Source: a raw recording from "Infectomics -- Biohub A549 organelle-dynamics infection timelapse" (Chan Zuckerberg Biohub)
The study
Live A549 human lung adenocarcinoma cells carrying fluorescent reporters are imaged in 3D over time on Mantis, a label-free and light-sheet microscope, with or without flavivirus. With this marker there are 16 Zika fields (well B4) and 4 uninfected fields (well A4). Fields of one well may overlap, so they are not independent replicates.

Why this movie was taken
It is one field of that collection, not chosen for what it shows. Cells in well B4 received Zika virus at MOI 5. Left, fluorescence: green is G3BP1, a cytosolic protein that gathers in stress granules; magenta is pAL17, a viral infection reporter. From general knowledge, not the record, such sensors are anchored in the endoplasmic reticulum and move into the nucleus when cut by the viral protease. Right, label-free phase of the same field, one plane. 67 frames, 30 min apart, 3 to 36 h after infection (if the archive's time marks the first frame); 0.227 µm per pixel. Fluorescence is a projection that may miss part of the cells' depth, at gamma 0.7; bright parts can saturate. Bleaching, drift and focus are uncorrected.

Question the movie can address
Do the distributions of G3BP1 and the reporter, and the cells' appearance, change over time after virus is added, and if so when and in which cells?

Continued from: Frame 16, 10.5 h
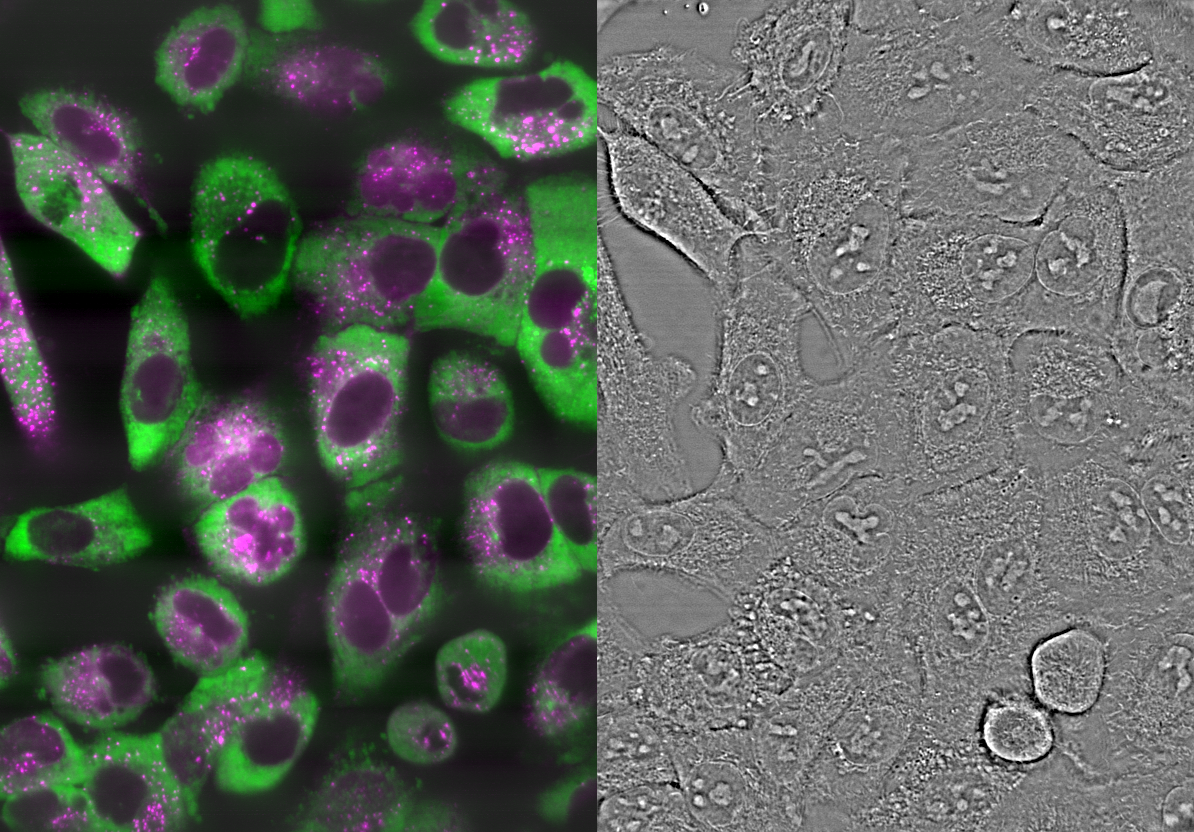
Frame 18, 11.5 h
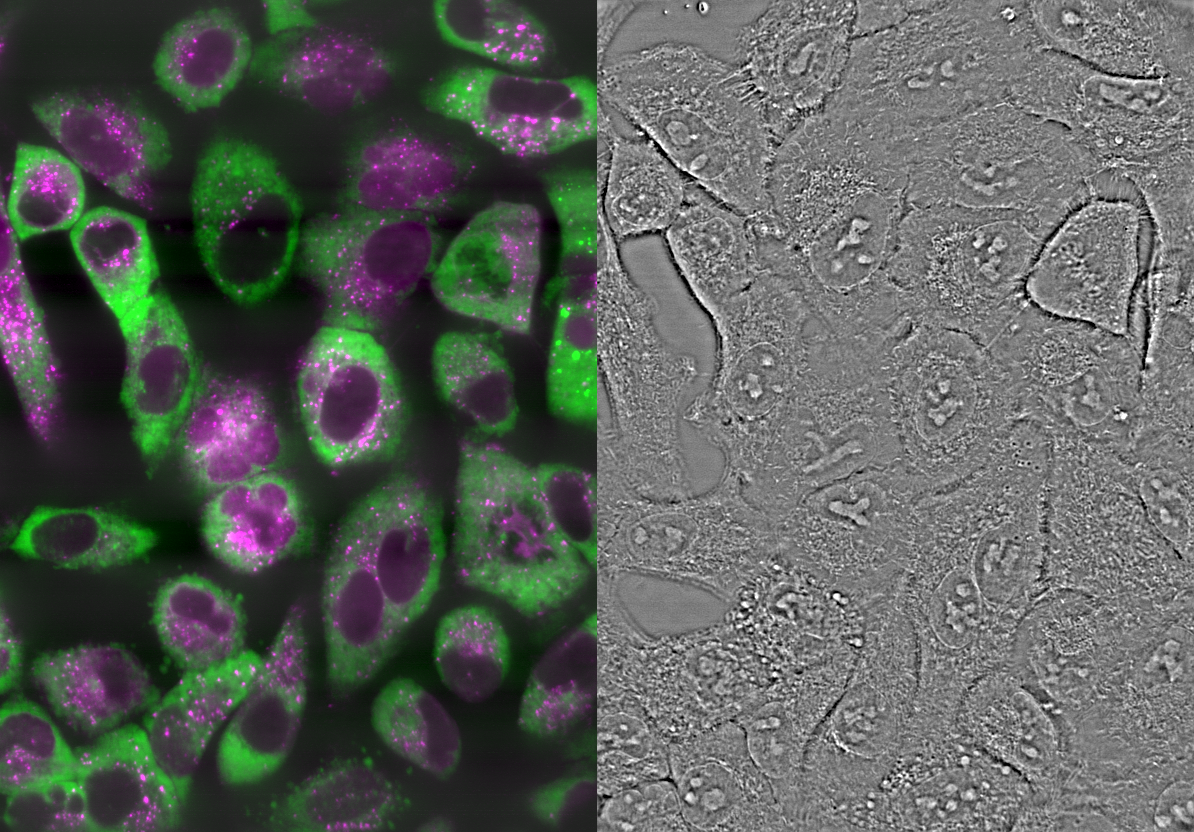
Cell division now dominates: one cell finishes mitosis and two more enter it, so infection, if present in these cells, has not yet stopped the cycle. The cell suspected of entering mitosis at 10.5 h has become two round daughters by 11 h. By 11.5 h they have G3BP1-excluding nuclei and are spreading. The earlier refractile daughters also re-form nuclei and flatten. Two cells with intact nuclei at 11 h have lost them by 11.5 h, as G3BP1 surrounds irregular central patches. One has pulled in on retraction fibres, while the other is still flat. pAL17 in the flat cell's centre follows envelope breakdown, so it is not evidence of cleavage.

The field-edge cell never becomes free of granules. At 11 h its outer cytosol is smooth, but small G3BP1 granules have gathered around its two nuclei beside the older cluster, and by 11.5 h a few bright points are scattered more widely. This may be a weak third round, about 2.5 h after the last onset, or leftovers coming into view, since little of the cell is inside the field.

The blebbing cell's fringe eases, then returns by 11.5 h, with its nucleus intact.

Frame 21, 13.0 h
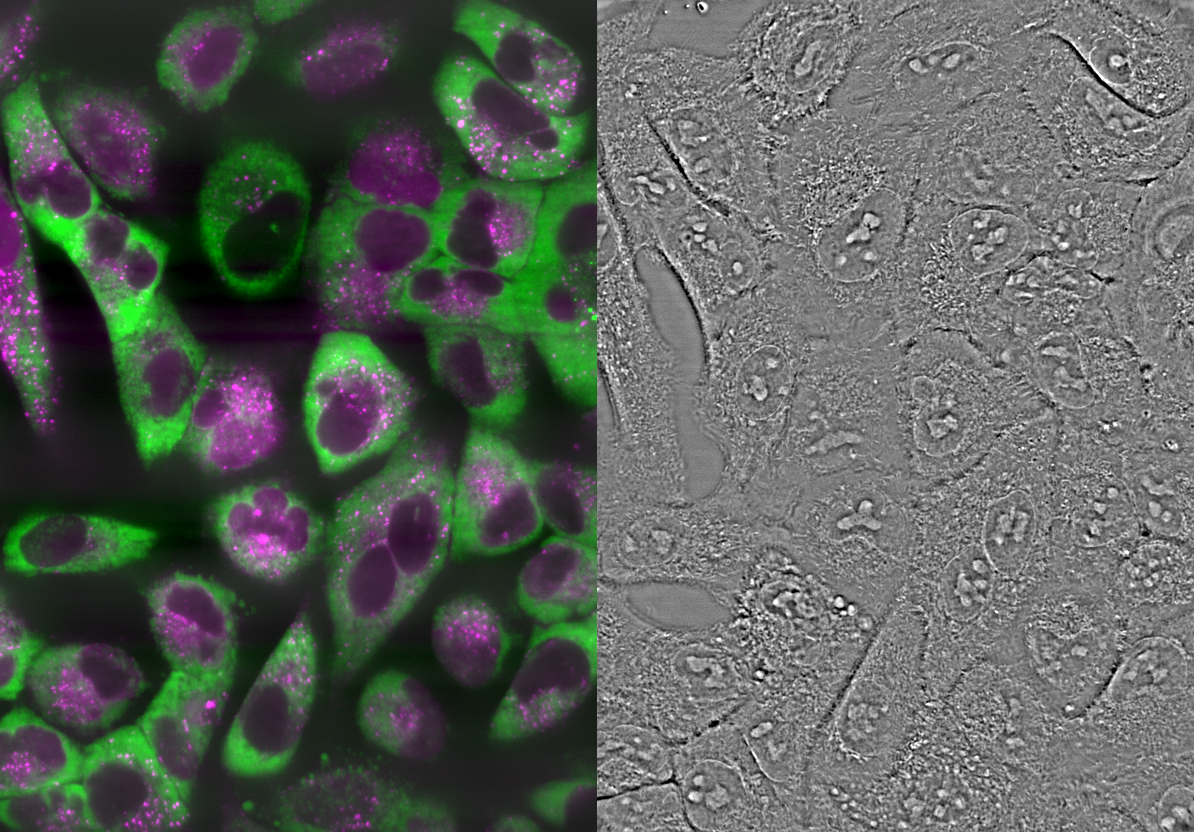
Both cells that were in mitosis complete it, so neither is arrested. The one on retraction fibres has split by 12 h, and G3BP1 outlines a separate chromatin mass in each rounded daughter. By 12.5 h both have nuclei that exclude G3BP1, and they are spreading. The other lines up its chromosomes at 12 h, separates into daughters by 12.5 h, and has flattened by 13 h. Several newborn nuclei soon look lobed: one daughter's nucleus is a single smooth oval at 12.5 h and has two lobes by 13 h. Lobing can therefore develop in an interphase nucleus soon after it re-forms, as the cell flattens. Lobed nuclei are also common in uninfected cells of this experiment, so they need not signify virus. pAL17 shows no convincing nuclear entry in most cells, although the elongated cell cut off by the field edge has a smooth reporter-rich area, probably its nucleus.

The other field-edge cell, the one with granules, still holds several at 12 h, few by 12.5 h, and a largely smooth cytosol by 13 h. This late burst is much weaker than the first two and only part of the cell is in view, so it adds little support for a regular cycle. The blebbing cell's fringe thins again, with its nucleus intact.

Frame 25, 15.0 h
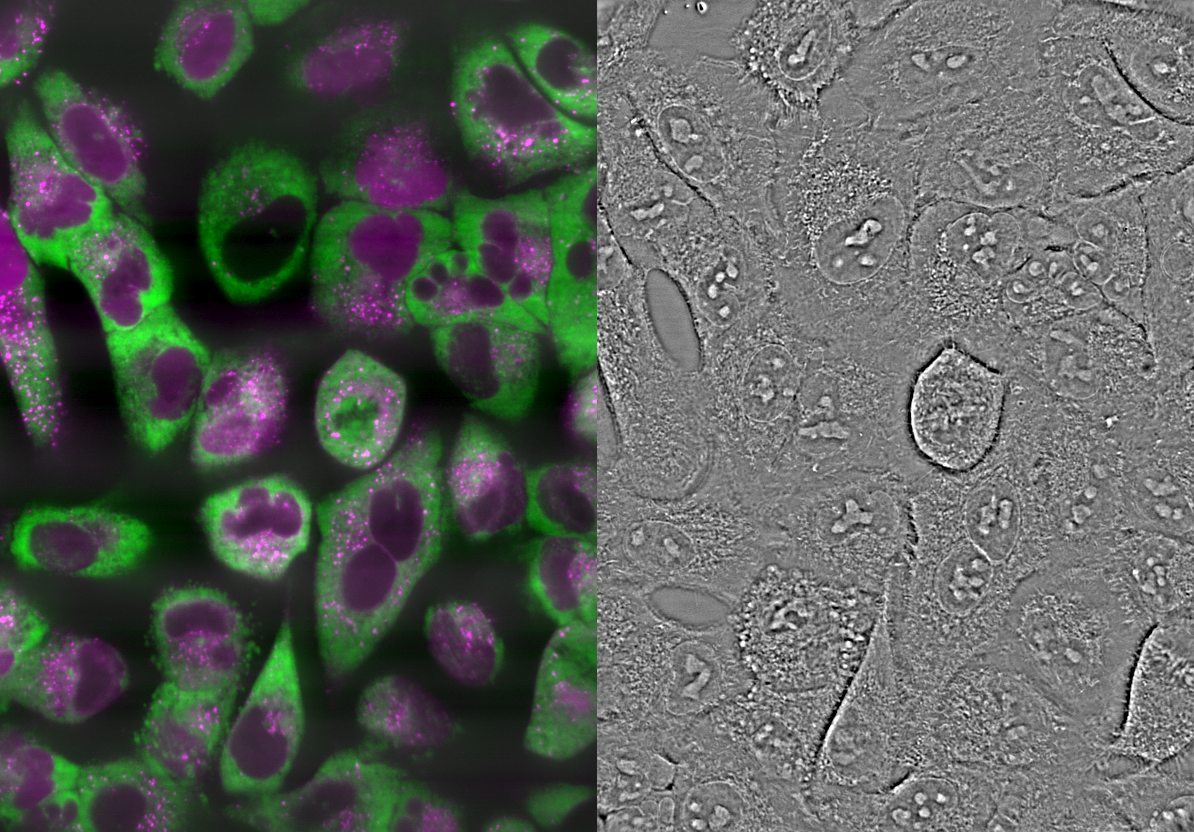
Division continues at 15 h, and nuclei of two cells may now hold reporter. A spread cell with an intact nucleus at 14 h draws in by 14.5 h and has rounded by 15 h. G3BP1 then fills its former nuclear area except for a dark ring, probably chromosomes circling the spindle axis. A cell at the opposite edge has also contracted and lost its dark nucleus, so it is probably entering mitosis.

In one daughter of the division that split by 12 h, two nuclear lobes become several round compartments by 15 h. This nucleus was a single smooth body just after mitosis, so it is probably budding connected lobes rather than carrying micronuclei left by faulty chromosome segregation.

The elongated cell cut off by the field edge has a smooth pAL17-rich area, probably its nucleus, which grows brighter than its cytoplasm from 13 to 15 h. In an upper-central cell the smooth nucleus also stands clearly above its cytoplasm by 15 h. Both fit early cleavage, though overexpression is an alternative; most other nuclei stay dim.

No clear new G3BP1 granule round appears in the field-edge cell. The blebbing cell's fringe thickens again, with its nucleus intact.

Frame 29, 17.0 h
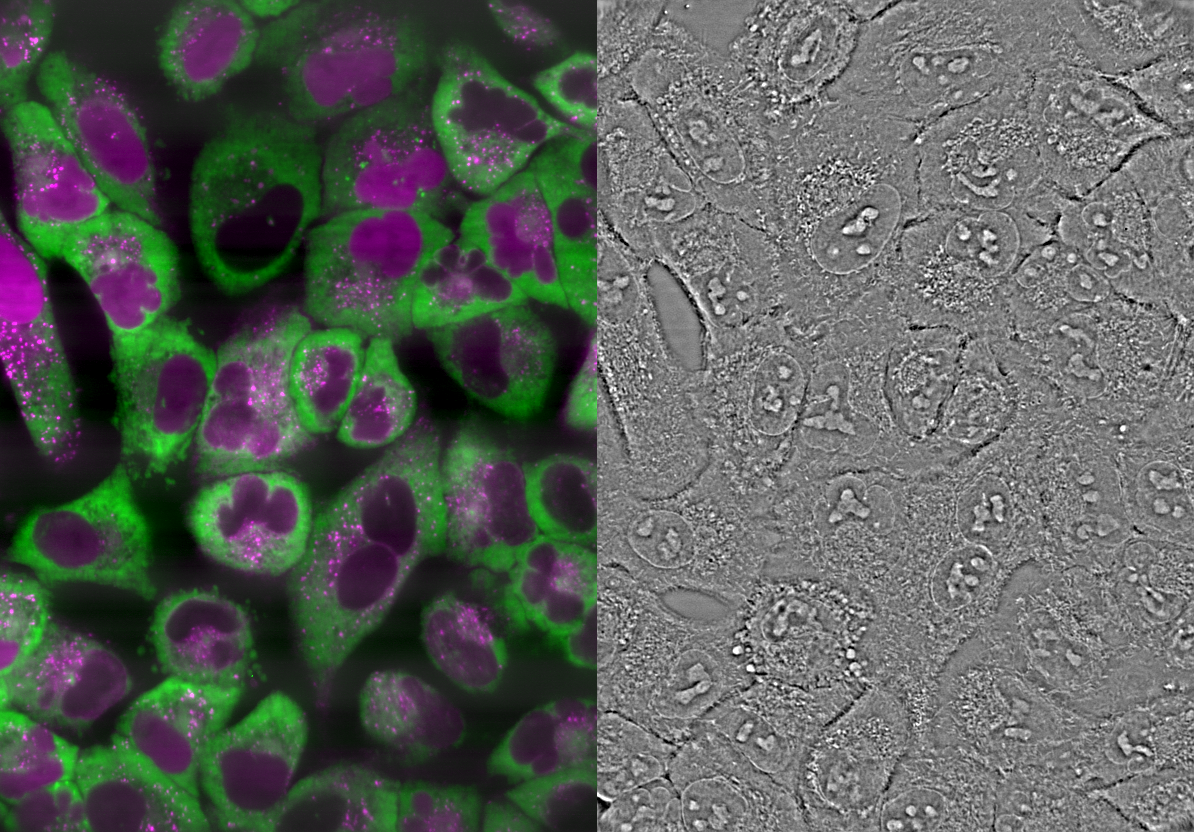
Reporter now favours the nucleus in several cells, so pAL17 cleavage is becoming plausible beyond the first candidates. In two adjoining upper-central cells, smooth nuclear pAL17 exceeds the surrounding cytoplasm. One was already bright at 15 h; the other's lobed nucleus sharpens out of a hazy signal by 17 h. Beside them, the nuclei of the two daughters born by 12 h were dark at 14 h and fill with reporter by 17 h without another division, as imported fragments would. The two abutting nuclei in the central elongated cell stay dim. Across the field, nuclear areas were about a fifth dimmer than their surroundings at 15 h and match them by 17 h; uninfected cells show no such rise. That fits patchy infection, with reporter entry at a time like that in dengue-infected reporter cells, about 12 h [PMC12336820].

The reporter-positive cell with the lobed nucleus forms a burst of small G3BP1 granules by 16 h, and several remain at 17 h, so condensation and nuclear reporter coexist here.

Division still succeeds: the central mitotic cell keeps its chromosome ring at 15.5 h, splits by 16 h and has nuclei in both daughters by 16.5 h. The cell at the opposite edge divides by 15.5 h, and its daughters flatten by 16 h. The pointed cell withdraws its tip and broadens. The old blebber persists, while a left-central cell newly grows G3BP1-containing protrusions by 17 h.

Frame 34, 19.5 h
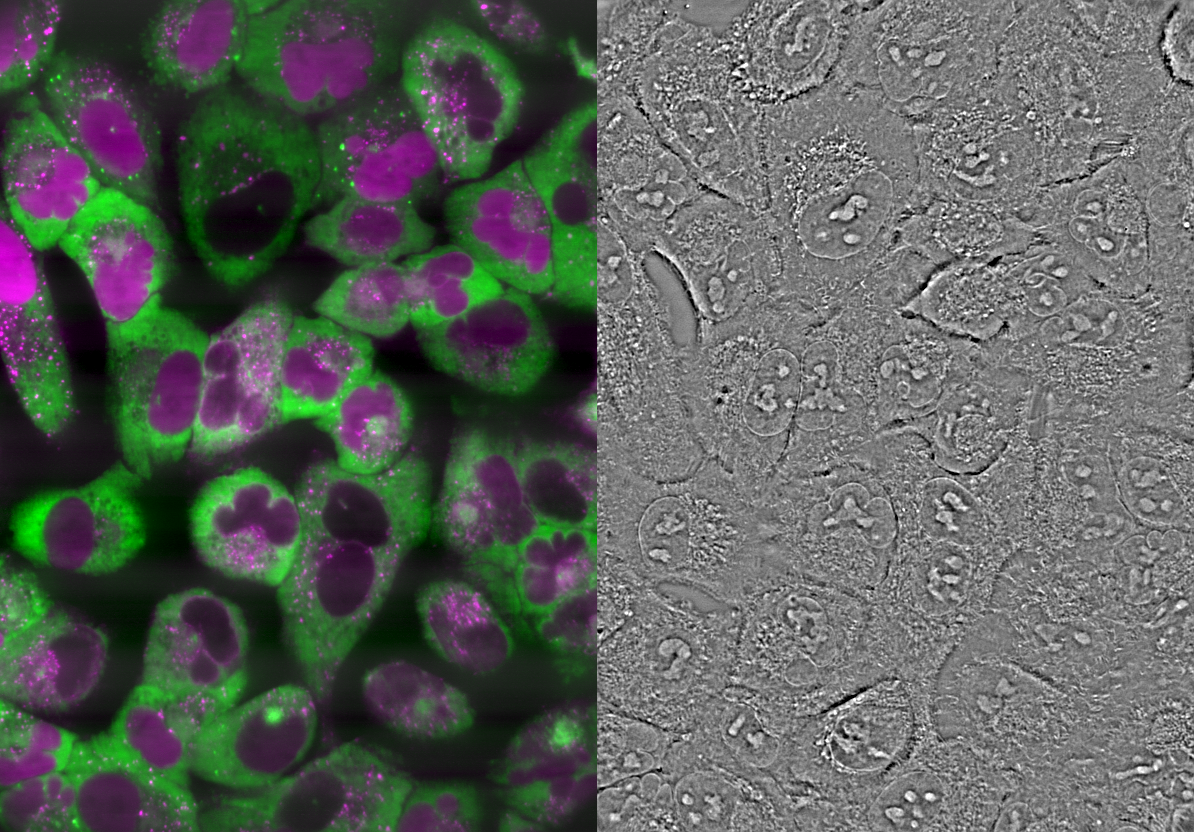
Reporter behaviour through a division strengthens the case that some pAL17 is soluble and nuclear-targeted. An upper-central cell with a pAL17-rich nucleus at 18 h loses its envelope by 18.5 h, spreading reporter through the cell. It rounds around a dark, plate-like chromosome region by 19 h, and by 19.5 h both daughters have pAL17-enriched nuclei. Such rapid re-import fits a cleaved, diffusible fragment better than ER overlying the nucleus, though overexpression remains possible. If the cell is infected, it can still divide.

Its reporter-positive neighbour with the lobed nucleus cycles its G3BP1 granules. Those seen from 16 h are nearly gone by 18 h, while one compact patch brightens beside the nucleus; by 19 h the patch fades and many small granules return across the cytoplasm, about 3 h after the first burst. In one lower cell a similar patch condenses beside the nucleus between 17.5 and 18.5 h, as the small granules around it thin out, and stays bright through 19.5 h. The patches may therefore be another form of G3BP1 condensate, gathered near the centrosome. Viral replication membranes are also possible, as G3BP1 can bind flavivirus RNA. The elongated cell's paired nuclei stay dim.

The left-central cell withdraws its protrusions by 18 h, and the small central pair is flatter and smooth by 19.5 h.

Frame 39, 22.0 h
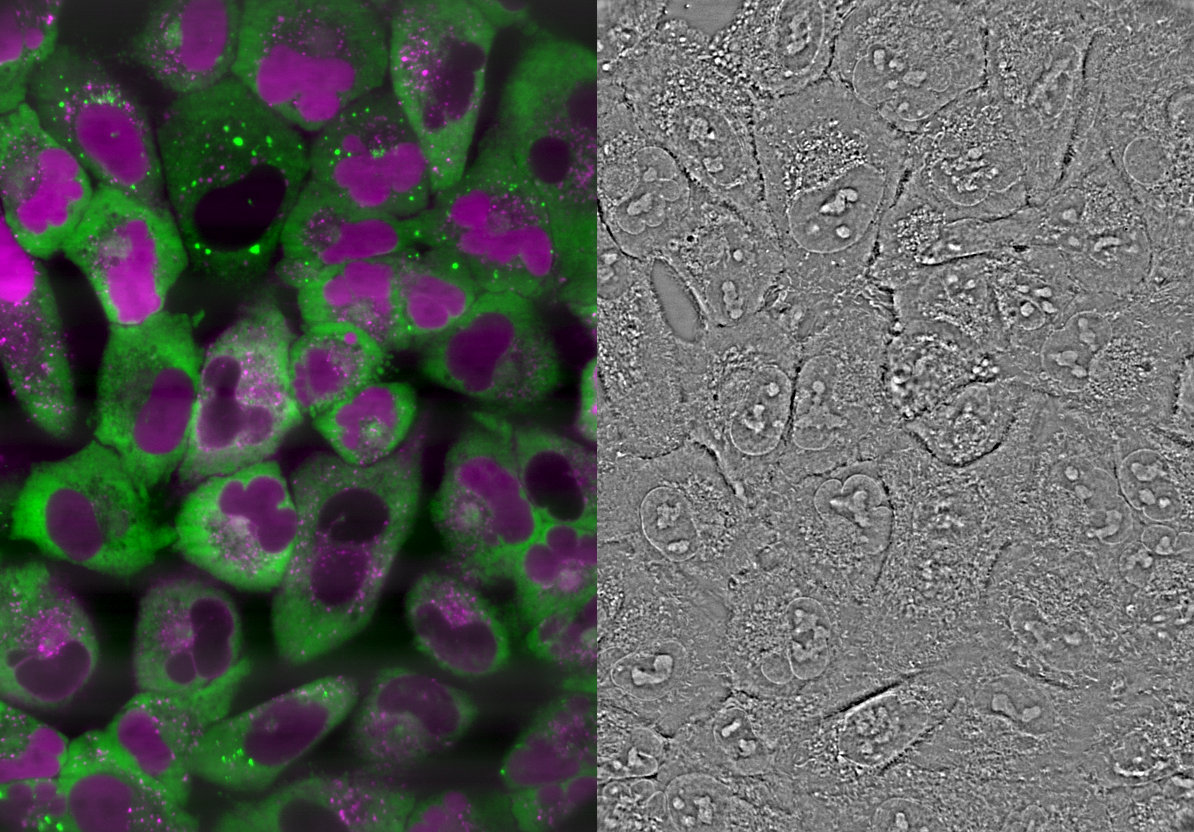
The large upper-central cell now mounts the clearest stress-granule response since the field-edge cell's cycles. Its G3BP1 is smooth at 19.5 h, gathers into small points by 20 h and forms bright, pAL17-free granules by 20.5 h. They persist to 22 h, some larger, probably by fusion. Diffuse G3BP1 is low here, so high expression alone is a poor explanation; stalled translation fits better. Yet its nucleus stays dark for pAL17. Either the stress is not viral, or this cell, whose reporter is about ten times dimmer than in its positive neighbours, makes too little to reveal cleavage. The reporter-positive neighbour with the lobed nucleus keeps its own granules throughout, and other pAL17-rich cells nearby gain a few points by 22 h, so condensation occurs with and without visible nuclear reporter.

The lower cell's compact G3BP1 patch shrinks by 21 h and leaves only a faint ring by 21.5 h, while small granules remain; reversal within about 3 h makes a stable replication site or aggregate less likely.

Blebbing remains reversible: a lower-left cell blebs at 20 h and smooths by 21.5 h, while one of the small central pair blebs at 20 h, calms, then blebs again at 22 h.

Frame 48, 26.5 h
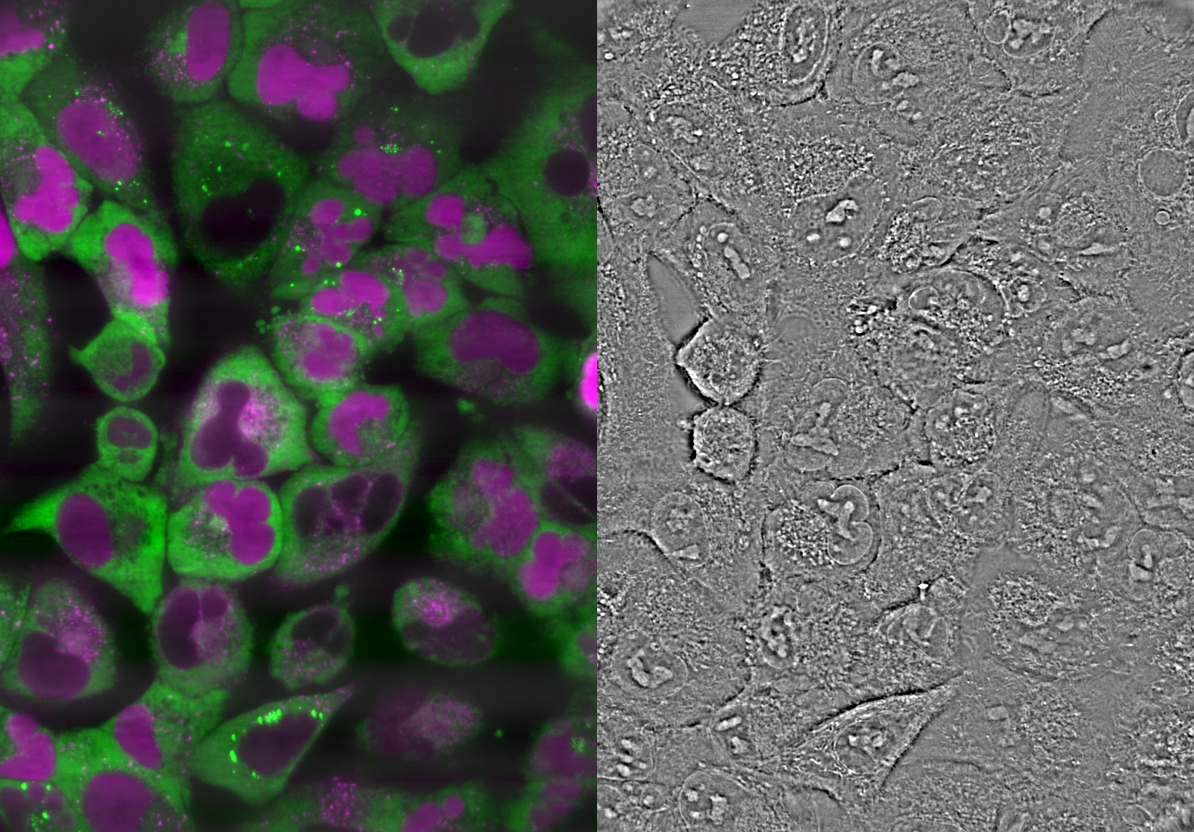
Division in the central elongated cell goes wrong, while a nearby cell moves its reporter into the nucleus. The elongated cell's paired, pAL17-poor nuclei are gone by 22.5 h as it rounds up, and by 23.5 h it has split three ways, consistent with a multipolar spindle. A binucleate cell probably carries extra centrosomes, a known cause of this error in cancer cells, so virus need not be involved. The third daughter stays separate, but by 25 h the other two look like one spread cell with several nuclei. They probably rejoined through incomplete cytokinesis, although tight overlap could look similar. By contrast, the left-central cell loses its nucleus by 25 h, cleaves by 26 h and has two daughters with re-formed nuclei by 26.5 h.

The lower of the two lobed central cells relocates pAL17 without dividing: its nucleus is dimmer than the cytoplasm at 22 h, overtakes it at about 23 h and is more than twice as bright by 26 h, as the perinuclear signal drains. Gradual import of a protease-cut fragment fits this well.

The large upper-central cell keeps its G3BP1 granules for several hours, then has mostly small remnants by 26.5 h, suggesting slower recovery than the field-edge cell. The lower pointed cell's small granules grow into bright clumps along its pAL17-dim nucleus from about 24 h, so granule formation still does not track nuclear reporter.

